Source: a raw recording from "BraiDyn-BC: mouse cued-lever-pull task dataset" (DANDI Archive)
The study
Water-restricted, head-fixed mice learned over 15 sessions to pull a lever with the right forelimb within 1 s of a tone and hold it for water, while the dorsal cortex was imaged. The collection links cortex-wide activity to behaviour during learning (25 mice).

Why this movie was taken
One excerpt, not chosen for its content, from training day 6 of female VG1-GC#119 (VGluT1-Cre::Ai162, 161 days old; 63 of 118 trials rewarded). GCaMP6s in excitatory neurons reports population calcium, not single cells, through intact skull. Left panel: blue-excited fluorescence, fixed contrast. Right panel: blue minus violet dF/F against each pixel's 25th percentile, -4.6% (black) to +24.2% (white); some blood-flow signal remains on vessels. Olfactory bulbs top, visual cortex bottom, left hemisphere left. 199 frames, 0-59.4 s, nine raw frames averaged each (about 0.3 s); brief events are blurred. No spatial scale. Tones (0.2 s, all missed, no water): 3.9, 8.7, 16.2, 22.6, 27.4, 36.0, 42.5, 51.1 s. Lever pulls: 12.7, 18.0-18.8, 31.9-32.4, 37.1-37.7, 38.5-38.9, 46.9-47.1, 52.5, 56.1-56.8 s. Lick contacts occur throughout; load-sensor movement is highest at 0-8, 38-42 and 46-48 s.

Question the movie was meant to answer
Does activity across the dorsal cortex change around tones, pulls, licks or body movement, and if so where and when?

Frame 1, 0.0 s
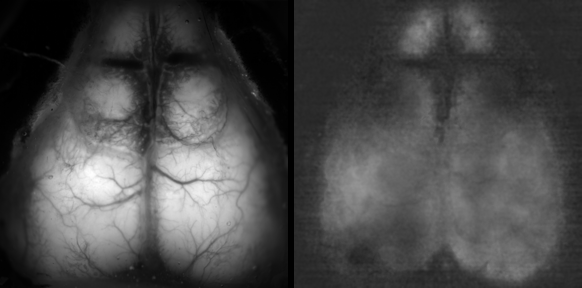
The excitatory neurons of the mouse's dorsal cortex and olfactory bulbs are being read out together through the skull, with GCaMP6s brightening as calcium enters active cells. Each patch pools many cell bodies and much neuropil. Behind the bulbs lie the frontal motor areas, then somatosensory cortex laterally, retrosplenial cortex along the midline and visual cortex at the back. Surface vessels and the midline sinus absorb light, so they stand out darkly in the raw fluorescence, where steady brightness also reflects expression and optical clarity.

In other work, sensory input, movement and arousal each recruit these areas, often widely, through thalamic, corticocortical and neuromodulatory pathways. The recording asks which of them engage around tones, pulls, licks and body movement. Pulling with the right forelimb should depend most on left sensorimotor cortex.

The animal is already moving, and the first tone is almost 4 s away. The left bulb and left lateral cortex, probably somatosensory, are the most active regions, both roughly 9% above their low-activity reference; sniffing may drive the bulb. Most of the cortex sits modestly above its reference, with right cortex raised back to its posterior margin. Left posterior cortex and lateral frontal cortex are quieter. Body movement may support this uneven state, but one frame cannot show that.

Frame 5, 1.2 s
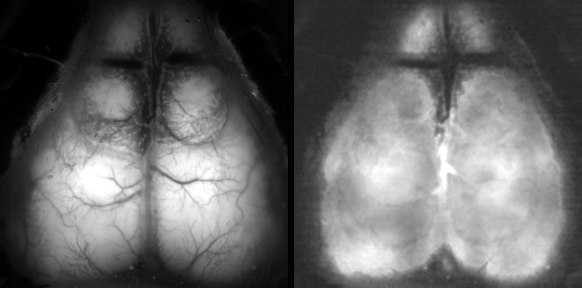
Excitatory populations across both hemispheres are now activated together. The cortex first settles, with the left lateral patch fading by 0.6 s, then climbs steeply over the next 0.6 s, roughly tripling its mean signal. Medial somatosensory cortex, probably including limb territory, and posterior visual cortex rise most on both sides, to about 20% above reference. Frontal cortex, quiet before, joins in more weakly. Raw fluorescence over somatosensory cortex brightens by a similar amount, supporting a real calcium rise.

No tone or pull occurs here, so neither can be the trigger. The animal does lick: contacts run from 1.0 to 1.4 s, and the rise begins within about one frame of the first. Licking, or the wider movement and arousal it belongs to, is therefore the best candidate, with body feedback probably strengthening the somatosensory response. The left olfactory bulb strengthens too, while the right barely changes.

The branching midline streak follows the sagittal sinus and its tributaries, so it probably reflects uncorrected blood volume or slight brain displacement rather than neurons.

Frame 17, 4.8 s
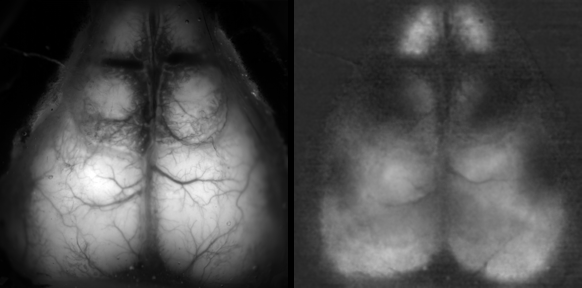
The shared activation breaks up into regional activity, with frontal and lateral excitatory populations quieting while medial somatosensory cortex stays engaged. Both somatosensory patches crest near 1.5 s and hold close to 20%. Frontal signal halves by 2.1 s, recovers slightly at 2.4 s just after another lick contact (2.3 s), then fades, probably reflecting reduced firing followed by slow GCaMP6s decay. Continuing movement could sustain the somatosensory populations through body feedback.

At the tone (3.9 s), calcium jumps within one frame, most sharply along the midline in probable retrosplenial cortex, which more than doubles, and then across visual cortex and its lateral borders near auditory cortex. Medial frontal cortex rises a little, while lateral frontal cortex stays near reference. Sound-driven input or arousal may contribute, but one tone during movement cannot separate them. The midline rise has largely gone by 4.8 s, and no pull follows.

The olfactory bulbs strengthen through about 4 s as frontal cortex quiets, so they do not simply follow frontal drive, then lose almost half their signal by 4.8 s. The midline streak fades by 1.8 s, too quickly for a typical blood-volume response, but vessels stay in register to about a tenth of a pixel; a fast venous change or slight out-of-plane movement remains possible.

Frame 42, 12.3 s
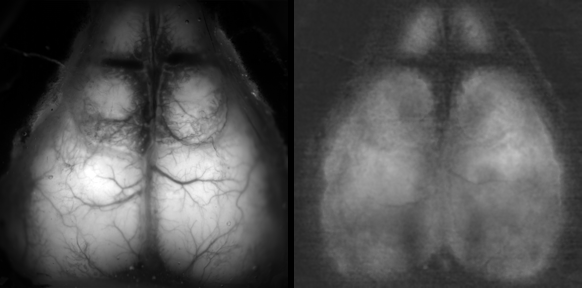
The cortex now alternates between shared activation and quiet. A small rise in frontal and lateral excitatory populations peaks at 6.0 s, and most areas are low by 7.2 s. A stronger bilateral surge climbs from 7.5 s to a crest at 8.1 s, matching lick contacts at 7.4–8.0 s, with a focal peak in right lateral somatosensory cortex, perhaps from whisker, face or forelimb feedback. Load-sensor movement is still high over these two seconds, but as an average it cannot show whether the body was still during the dip and moving during the surge. The surge is already fading at the second tone, faster in frontal cortex than in the right somatosensory patch, and by 11.1 s nearly the whole cortex is near its reference, when movement is also low.

By 12.3 s both hemispheres, including frontal motor areas, are active again, just after a lick contact at 12.1 s and before the registered pull at 12.7 s. Licking, pull preparation, early limb movement or arousal could each contribute. The right side is at least as active as the left, so this is not a selective contralateral forelimb command.

The bulbs fall steeply to a low at 5.4 s, strengthen around 8.5 s late in the surge, and are low again by 11.1 s, so they share much of the brain-wide fluctuation.

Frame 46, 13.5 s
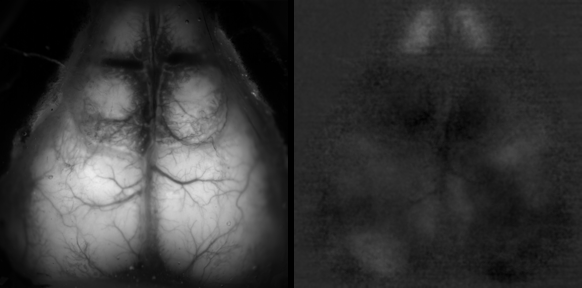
The shared activation crests around the lever pull and then collapses across the cortex within a second, so this brief pull is not followed by sustained cortical activity. Excitatory populations in somatosensory and posterior visual cortex strengthen on both sides by 12.6 s. Frontal motor areas fade first, clearly by 12.9 s, while somatosensory and visual cortex hold on longer. This order would fit motor drive ending before sensory feedback, although regional calcium and blood-flow kinetics could also differ. Left somatosensory cortex rises with the pull, but the right focal peak is as strong or stronger, so forelimb-specific laterality is still not evident.

By 13.5 s only weak right somatosensory, left visual and midline posterior signals remain. Medial frontal cortex falls below its reference on both sides. Raw fluorescence dims too, but so fast a fall, with vessels darkening earlier, suggests that delayed blood inflow probably adds to reduced firing. The bulbs crest at 12.9 s, slightly after the cortex, and have lost half their signal by 13.5 s, so they follow this event with a short delay.

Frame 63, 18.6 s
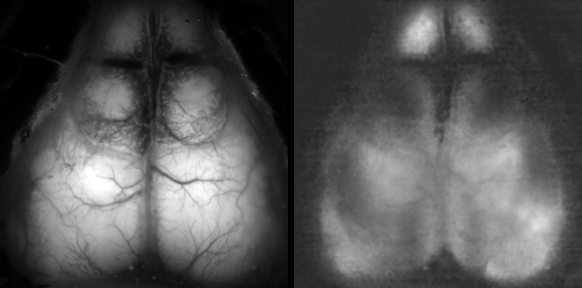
Excitatory activity moves from frontolateral motor cortex to sensory cortex around the second pull. Before that the cortex is mostly quiet, with one brief exception at the 16.2 s tone: left lateral somatosensory cortex, frontal cortex and both visual areas rise over two frames, the lateral patch to about 9%, while medial somatosensory cortex lags, and most of this is gone by 16.8 s. No pull or lick contact accompanies it, so it is a candidate tone response, though a small unregistered movement or coincidence remains possible.

By 17.7 s, just before the pull registers, frontolateral cortex activates on both sides to about 9% while posterior cortex falls below its reference. This territory probably includes anterolateral motor cortex, whose face and mouth field partly overlaps the rostral forelimb area (PMC10255067). No lick contact is recorded here, so forelimb preparation or orofacial movement short of a lick could explain it. By 18.6 s, late in the pull, those areas have quieted while somatosensory, retrosplenial and posterior cortex are strongly active and medial frontal cortex moderately so, consistent with body feedback plus arousal.

Right posterior cortex is as strong as somatosensory cortex, near the visual–auditory border, again without left forelimb dominance. The bulbs dim before the pull and then surge, perhaps with renewed sniffing.

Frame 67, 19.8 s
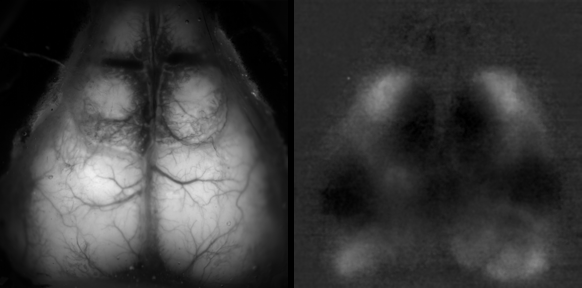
The excitatory populations repeat the frontolateral pattern seen before the second pull, this time with no registered pull, tone or lick contact. The shared activation persists to 18.9 s, as the pull ends, with right posterior cortex peaking, then collapses. Frontal cortex falls below its reference first, from 19.2 s, while somatosensory and visual cortex fade more slowly, the same order as after the first pull.

Between 19.5 and 19.8 s, frontolateral cortex switches on on both sides, to the same 9% as at 17.7 s, while medial frontal and lateral somatosensory territory lie below reference and visual activity is fading. This recurrence weakens a pull-specific account of the 17.7 s event, and the absence of contacts means licking itself is not shown either. Whisking, sniffing, jaw movement, an unregistered limb movement or movement preparation remain possible. The lows could reflect withdrawn excitation, local inhibition or delayed blood inflow; dimmer raw fluorescence cannot separate these.

The bulbs fade to reference by 19.8 s, again low when frontolateral cortex is active.

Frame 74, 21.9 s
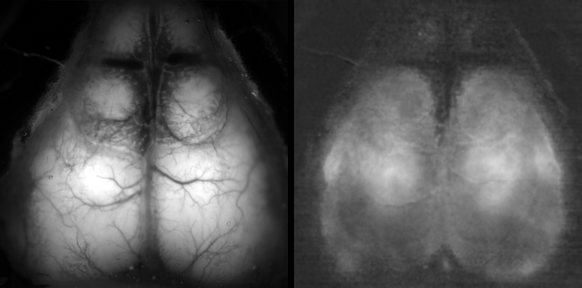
The excitatory populations pass from near silence into another shared activation, with no tone or registered pull but with lick contacts at 21.5–21.9 s. The frontolateral episode ends within about 0.6 s, and by 20.4 s most of the cortex is near its reference. At 21.0 s medial frontal motor and lateral somatosensory cortex recover weakly on both sides. Midline, probably retrosplenial, cortex follows at 21.3 s, and nearly the whole cortex rises by 21.6 s, as licking begins. The weak early recovery precedes the first contact, so it may reflect preparation, early movement or arousal.

By 21.9 s medial somatosensory cortex, probably limb and trunk territory, dominates symmetrically, and raw fluorescence brightens there too. As at 1.2 s, this fits licking with arousal and bilateral body feedback. Streaks along midline vessels flash and fade again, so a fast vascular change or slight brain movement may accompany it and could exaggerate the lateral rims.

The bulbs fall well below reference from 20.1 to 21.3 s, lowest after frontolateral cortex has quieted, then recover with the surge. This weakens the suggested link between low bulb activity and frontolateral drive; altered breathing or sniffing remains possible.

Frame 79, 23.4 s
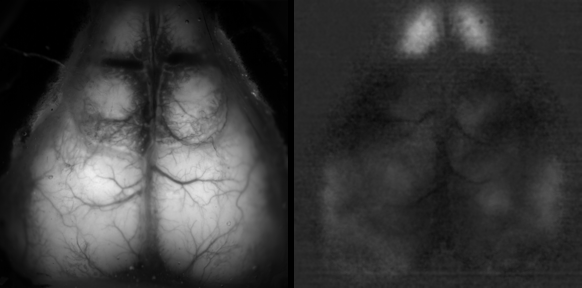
The shared excitation peaks around 21.9–22.2 s and then collapses over about a second, while the olfactory bulbs keep rising. Frontal populations fall first again, as after both pulls. Because no pull occurred here, this order belongs to the widespread events in general and is not specific to pulling. Medial somatosensory cortex holds on longer, especially a compact right posterior patch, perhaps hindlimb or trunk territory receiving continued body feedback.

The decline is already under way around the 22.6 s tone. Half a second later medial frontal cortex rebounds for a single frame, by about 2%, with a smaller rise near the lateral margins, then keeps falling, so the tone adds little at most. Weak signal along both lateral margins, near auditory cortex, predates the tone and could simply be residual.

By 23.4 s frontolateral cortex is below its reference and surface vessels stand out darkly, so delayed blood inflow probably deepens the apparent silence.

The bulbs climb steadily from 21.6 s, before the tone, and are strongly active by 23.4 s, peaking more than a second after somatosensory cortex. A lag this long could reflect renewed sniffing after the movement.

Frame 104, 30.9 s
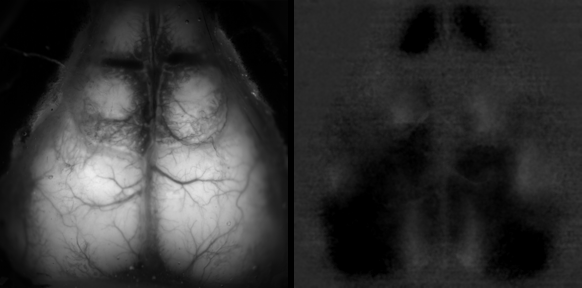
The excitatory populations repeat the frontolateral-to-sensory sequence seen around the second pull, now without a pull and leading into licking. From a quiet cortex, frontolateral cortex begins to rise on both sides at 25.2 s and reaches about 10% at 25.5 s, before lick contacts at 25.9–26.3 s, while posterior cortex is low. Somatosensory cortex surges once contacts begin, peaking at 26.4 s, and by 27.0 s frontal signal is weak while medial somatosensory cortex dominates bilaterally. The sequence is therefore not pull-specific; here lick preparation followed by movement and body feedback explains it well.

This surge precedes the 27.4 s tone. By 28.5 s it has collapsed, leaving frontal cortex below reference, so no sustained tone response follows.

The bulbs are low with frontolateral activity and high at 27.3–27.6 s, after the sensory peak, perhaps through breathing. They are low again at 30.9 s without strong frontolateral activity, so the link is incomplete.

At 30.3 s a paired midline strip, probably retrosplenial, stands out for one frame above a low posterior cortex, with no tone, pull or lick. At 30.9 s, a second before the next pull, visual and medial somatosensory cortex are below reference, through withdrawn excitation or delayed blood inflow. Small medial frontal, right lateral and paired posteromedial territories stay weakly active, with no left motor dominance.

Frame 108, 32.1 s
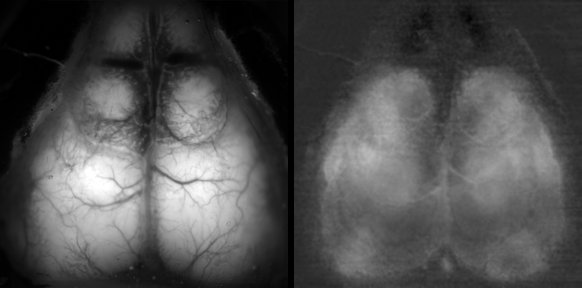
The excitatory populations shift from suppression to bilateral activation around the third pull, over about 0.6 s. Posterior suppression eases by 31.5 s, with weak visual and lateral islands. By 31.8 s the frontal and lateral cortex has risen on both sides, and by 32.1 s, during the pull, somatosensory and posterior visual cortex are also strong. Lick contacts (31.8–32.5 s) and the pull (31.9 s) begin almost together with the rise, so neither lick from pull nor motor command from feedback can be separated at 0.3 s averaging. The last tone was over four seconds ago, so it is an unlikely trigger.

A left band from frontolateral into somatosensory cortex, probably including forelimb territory, is about a tenth stronger than its right counterpart. This is the first hint of the expected contralateral bias, though it is modest, sits on shared movement and arousal drive, and needs repeating. Medial frontal and midline territory lags.

Midline vessels flash at 31.8 s and the skin edge is outlined at 32.1 s, so slight head movement or a fast vascular change may exaggerate the borders. The bulbs stay suppressed until 31.8 s, then recover towards reference after the cortex rises.

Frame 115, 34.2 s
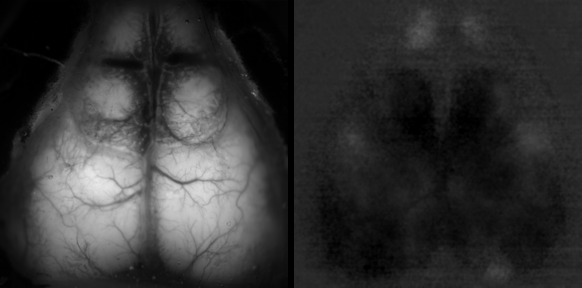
The excitatory populations concentrate in somatosensory cortex as the third pull ends, then fall silent. Medial and lateral somatosensory territory, probably including forelimb and hindlimb areas, strengthens on both sides to a peak around 32.7 s, just after the lever is released, while posterior visual cortex is already fading. Peaking this late fits body feedback from the pull and release, though slow GCaMP6s kinetics also delay the peak. The right side catches up with and locally exceeds the left, so the left bias noted at 32.1 s was brief and does not establish contralateral forelimb drive.

Frontal cortex again fades ahead of somatosensory cortex and is deeply below reference by 34.2 s, leaving small lateral somatosensory patches and a right posterior visual focus. Surface vessels turn from bright to dark by 32.7 s, so incoming blood may deepen the later low, alongside reduced firing.

The bulbs recover from 32.4 s, peak near 33.6 s as cortex collapses, then weaken, again suggesting partly separate, perhaps sniffing-related, drive.

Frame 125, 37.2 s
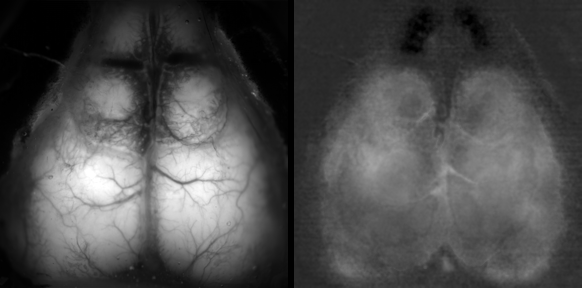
The excitatory populations switch from intermittent midline activity to a cortex-wide surge as licking and the fourth pull begin together. At 34.8 s, paired strips of probably retrosplenial cortex stand above the suppressed somatosensory cortex on both sides. They vanish by 35.4 s, when nearly all cortex is below reference, return from 35.7 s, reach a similar 5% at the 36.0 s tone and then persist more weakly. In other work retrosplenial cortex can be active during quiet states, so internally generated activity between movements is plausible; the tone may have added to the second episode, which had already begun.

Visual cortex is deeply suppressed from 35.4 s, before the tone, so the tone did not cause this. A focus near the right visual–auditory border strengthens by 36.6 s. It could be sound-related, but it is one-sided and appeared during an earlier surge, so the link is weak.

By 37.2 s, just after the pull and lick contacts register (both 37.1 s), both hemispheres are active, with the left somatosensory patch about a tenth stronger, probably near forelimb territory. This repeats the modest left bias at 32.1 s, although shared drive dominates, and midline vessels flash. The pull starts 1.1 s after the tone, just too late for reward.

The bulbs are below reference by 36.0 s, before the surge and without strong frontolateral activity, further weakening that link.

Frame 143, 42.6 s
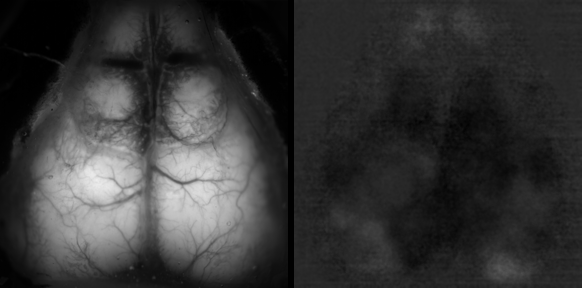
Excitatory populations fire in two bilateral surges during the period of strongest body movement, and the larger one comes with licking rather than a registered pull. Somatosensory cortex, probably limb and trunk territory, is strong at 38.1 s, between pulls, and stays strong at 39.0 s, just after the fifth, while frontal cortex fades. By 39.9 s activity has largely collapsed, with frontal cortex at or below reference; the two-second movement averages cannot show whether the body also paused.

From 40.2 s, with lick contacts at 40.2–40.5 s, frontal cortex rejoins and somatosensory cortex climbs to about 23% by 40.8 s, above its level around either pull, and raw fluorescence brightens too. Licking, whole-body movement and its feedback, with arousal, therefore probably matter more than the lever. The left bias at 37.2 s is gone by 38.1 s, and the two sides are nearly equal at 40.8 s. Medial posterior cortex, probably including retrosplenial, participates least, opposite to its quiet-state strips.

Paired medial frontal patches linger at 41.7 s. By 42.6 s nearly all cortex is low as movement subsides; the tone has only just begun, so its effect cannot be judged. The bulbs recover by 38.1 s, peak near 39.0 s and fade with the cortex.

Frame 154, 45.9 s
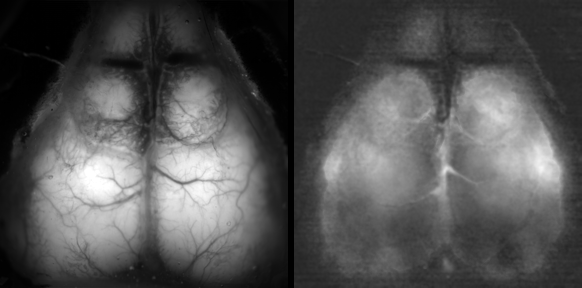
Excitatory populations across both hemispheres rise briefly just after the tone, then activate far more strongly as licking starts, about a second before the next pull. The cortex was nearly silent at tone onset. At 42.9 s the paired midline strips, probably retrosplenial, jump first and most, from about −2% to 7% in one frame; by 43.2 s medial somatosensory and medial frontal cortex dominate instead. The auditory margins rise less, which favours arousal, association input or a small movement over a purely auditory response. No pull or lick accompanies it, so it is one of the clearest tone-linked changes so far, but similar midline strips have appeared without a tone, so coincidence remains possible. It is largely gone by 44.4 s.

At 45.3 s frontal motor and lateral somatosensory cortex activate weakly on both sides while paired visual territories are deeply below reference, perhaps through local inhibition, withdrawn excitation or blood inflow. Frontal cortex then jumps at 45.6 s, as lick contacts begin (45.6–46.2 s), and by 45.9 s almost the whole cortex has joined, strongest in right frontal and lateral somatosensory cortex, so again without left forelimb dominance. Licking with early movement best explains it; bright midline vessels and outlined skin suggest that slight movement exaggerates the edges.

The bulbs stay active to 44.7 s as cortex quiets, then drop with frontal onset, partly restoring that link.

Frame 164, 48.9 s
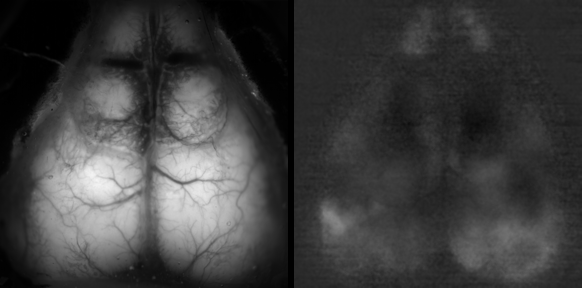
The excitatory populations pass activity from frontal to somatosensory and then to visual cortex around the sixth pull, during the second high-movement period. Somatosensory cortex, probably including limb territory, is already strong on both sides at 46.5 s, before the lever registers but just after lick contacts end at 46.2 s, so licking, early movement or arousal must contribute. Frontal cortex fades through the pull, while medial somatosensory cortex holds until about 47.4 s, consistent with continuing body feedback. Right lateral somatosensory cortex, which led at the start, decays quickly, while the left stays active, so the left is about one and a half times the right at 47.1 s and twice at 47.7 s. This is the clearest left-sided asymmetry at a pull so far, but it lies laterally, perhaps in face or whisker territory, and arises mainly because the right side falls.

Visual cortex, suppressed before the surge, outlasts the rest, especially on the right. By 48.9 s frontal cortex is at or below reference, and mainly right visual cortex and a left posterolateral focus remain. No tone has sounded for six seconds, so that focus is not tone-evoked. Vessels darken from about 47.4 s, so blood inflow probably deepens the fall. Retrosplenial cortex again participates least.

The bulbs climb to about 20% near 48 s as frontal cortex quiets, then drop steeply from 48.3 s, perhaps following a sniffing bout.

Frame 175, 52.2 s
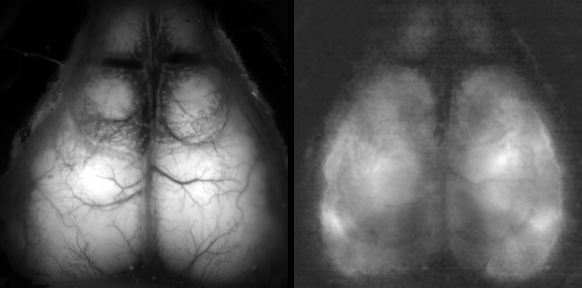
The excitatory populations run the frontal-to-somatosensory sequence again, this time spanning the tone and leading into licking and the seventh pull. The cortex is nearly silent at 49.5 s apart from posterolateral foci, then frontal motor territory activates on both sides from 50.1 s, reaching about 7% at 50.4 s, while medial somatosensory cortex stays low and a weak retrosplenial strip appears. This begins a second before the tone and well before any lick contact, so neither started it; movement preparation or arousal could.

Around the tone, visual cortex is deeply suppressed. Frontolateral cortex, which had sagged, rebounds to 9% by 51.3 s, and as lick contacts begin (51.5–51.8 s) nearly the whole cortex rises, with frontal and lateral areas strongest at 51.6 s. The tone may have prompted this through arousal or by provoking the licks. By 52.2 s, still before the lever registers, somatosensory cortex dominates, sharpest on the right, so left forelimb bias is again absent. Paired foci near the auditory borders also brighten, though the left one was active before the tone.

The bulbs fall around frontal onset, reach their lowest near the tone, and recover with the surge.

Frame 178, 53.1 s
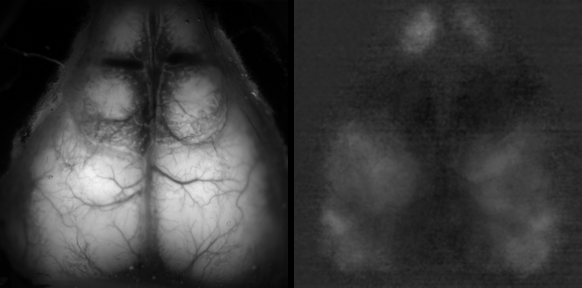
The excitatory populations are already past the crest of their shared activation when the seventh pull registers, then shut down from front to back within about 0.6 s. At 52.5 s somatosensory cortex on both sides is still near its peak and right visual cortex has strengthened, but frontal motor cortex, lateral more than medial, is weakening. Frontal signal is almost gone by 52.8 s and below reference by 53.1 s, together with the probable retrosplenial territory. Lick contacts ended at 51.8 s, so the surge follows licking and its associated movement more closely than the lever. The pull comes about 1.4 s after the tone, too late for reward.

Somatosensory cortex fades more slowly, the right side as an oblique band that may span hindlimb and forelimb territory, so a left forelimb bias is absent once more. Paired posterolateral foci also linger, bilateral but late for a 0.2 s tone; movement-related input or slow GCaMP6s decay could sustain them. So fast a collapse probably includes blood inflow.

The bulbs surge through 52.8 s as frontal cortex quiets, then begin to weaken, the right more clearly.

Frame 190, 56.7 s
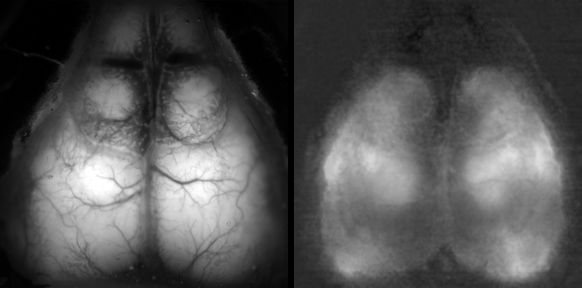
The excitatory populations pass from silence through midline activity into another shared surge, spanning the eighth pull and its licking. Almost the whole cortex is below reference at 53.7 s, again through withdrawn excitation, blood inflow or both. By 54.9 s paired, probably retrosplenial strips stand out on both sides, with small posterior visual foci, while lateral cortex stays low. This repeats the 34.8 s pattern and supports a quiet-state network active between movements, although blood clearing unevenly could contribute.

Weak frontal and right medial somatosensory signals join by 55.5 s, before the lever or lick sensor registers, without the strong frontal-first phase seen earlier. At 56.1 s the right somatosensory patch leads the left, the reverse of a right-forelimb prediction, so postural or other-limb feedback is plausible. The steep part of the rise comes by 56.4 s, as lick contacts (56.2–56.6 s) join the pull. By 56.7 s, late in the pull, both sides are strongly active, with lateral frontal and posterior visual cortex recruited and retrosplenial cortex again comparatively weak.

The bulbs plunge by 54.3 s and stay deeply suppressed to 56.1 s, without strong frontolateral activity at first, so that link weakens again. They recover towards reference only after the cortex rises.

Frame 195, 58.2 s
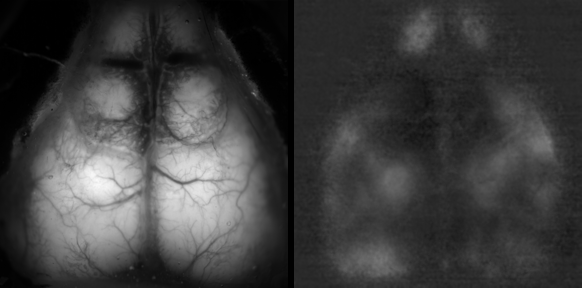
The excitatory populations reach their peak just after the eighth pull ends, then fall silent over about a second. At 57.0 s, just after the lever is released, somatosensory and lateral frontal cortex are strongest on both sides, with the right ahead, so a right-forelimb bias is again missing. As after the third pull, the late peak fits body feedback, plus slow GCaMP6s kinetics.

Medial frontal cortex fades first and is below reference by 57.9 s, but right lateral frontal cortex outlasts it. This refines the earlier front-to-back description: orofacial or other motor drive may continue laterally. At 58.2 s a compact left medial somatosensory focus, perhaps hindlimb, a weaker right band and left visual cortex remain. A major right vessel darkens at the peak, so blood inflow may already be starting and could deepen the fall.

The bulbs recover from 57.0 s and are strongly active by 57.3 s, while frontolateral cortex is still high, further weakening their opposed link.

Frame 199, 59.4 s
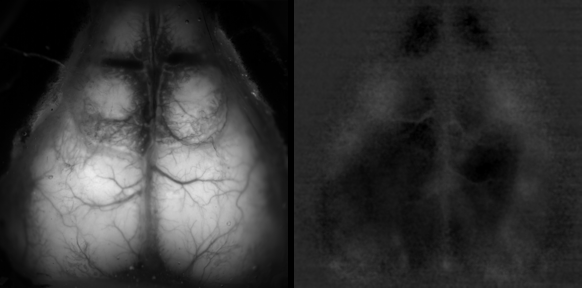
The excitatory populations finish falling silent, then restart in frontolateral cortex on both sides, with no tone, registered pull or lick contact to trigger it. The left medial somatosensory focus fades through 58.5 s, and by 58.8 s nearly all cortex is low except a small right posterior visual focus. Within the next 0.3 s frontolateral cortex switches on, to about 4%, then weakens by 59.4 s. The place matches the 19.8 and 25.5 s events at less than half their strength. The earlier one led to no immediate surge and the later one to licking, so movement preparation or small orofacial movement fits; whether a sensory surge follows is not recorded.

At 59.4 s the deepest low is in right medial somatosensory cortex, which was strong in the last surge. Withdrawn excitation, local inhibition or delayed blood inflow could explain it, and vessels outlined beside it show that blood signal remains.

The bulbs fall below reference just as frontolateral cortex activates, favouring a recurrent but inconsistent link. Overall, surges track lick contacts and body movement far more consistently than tones, and no pull shows sustained left forelimb dominance.

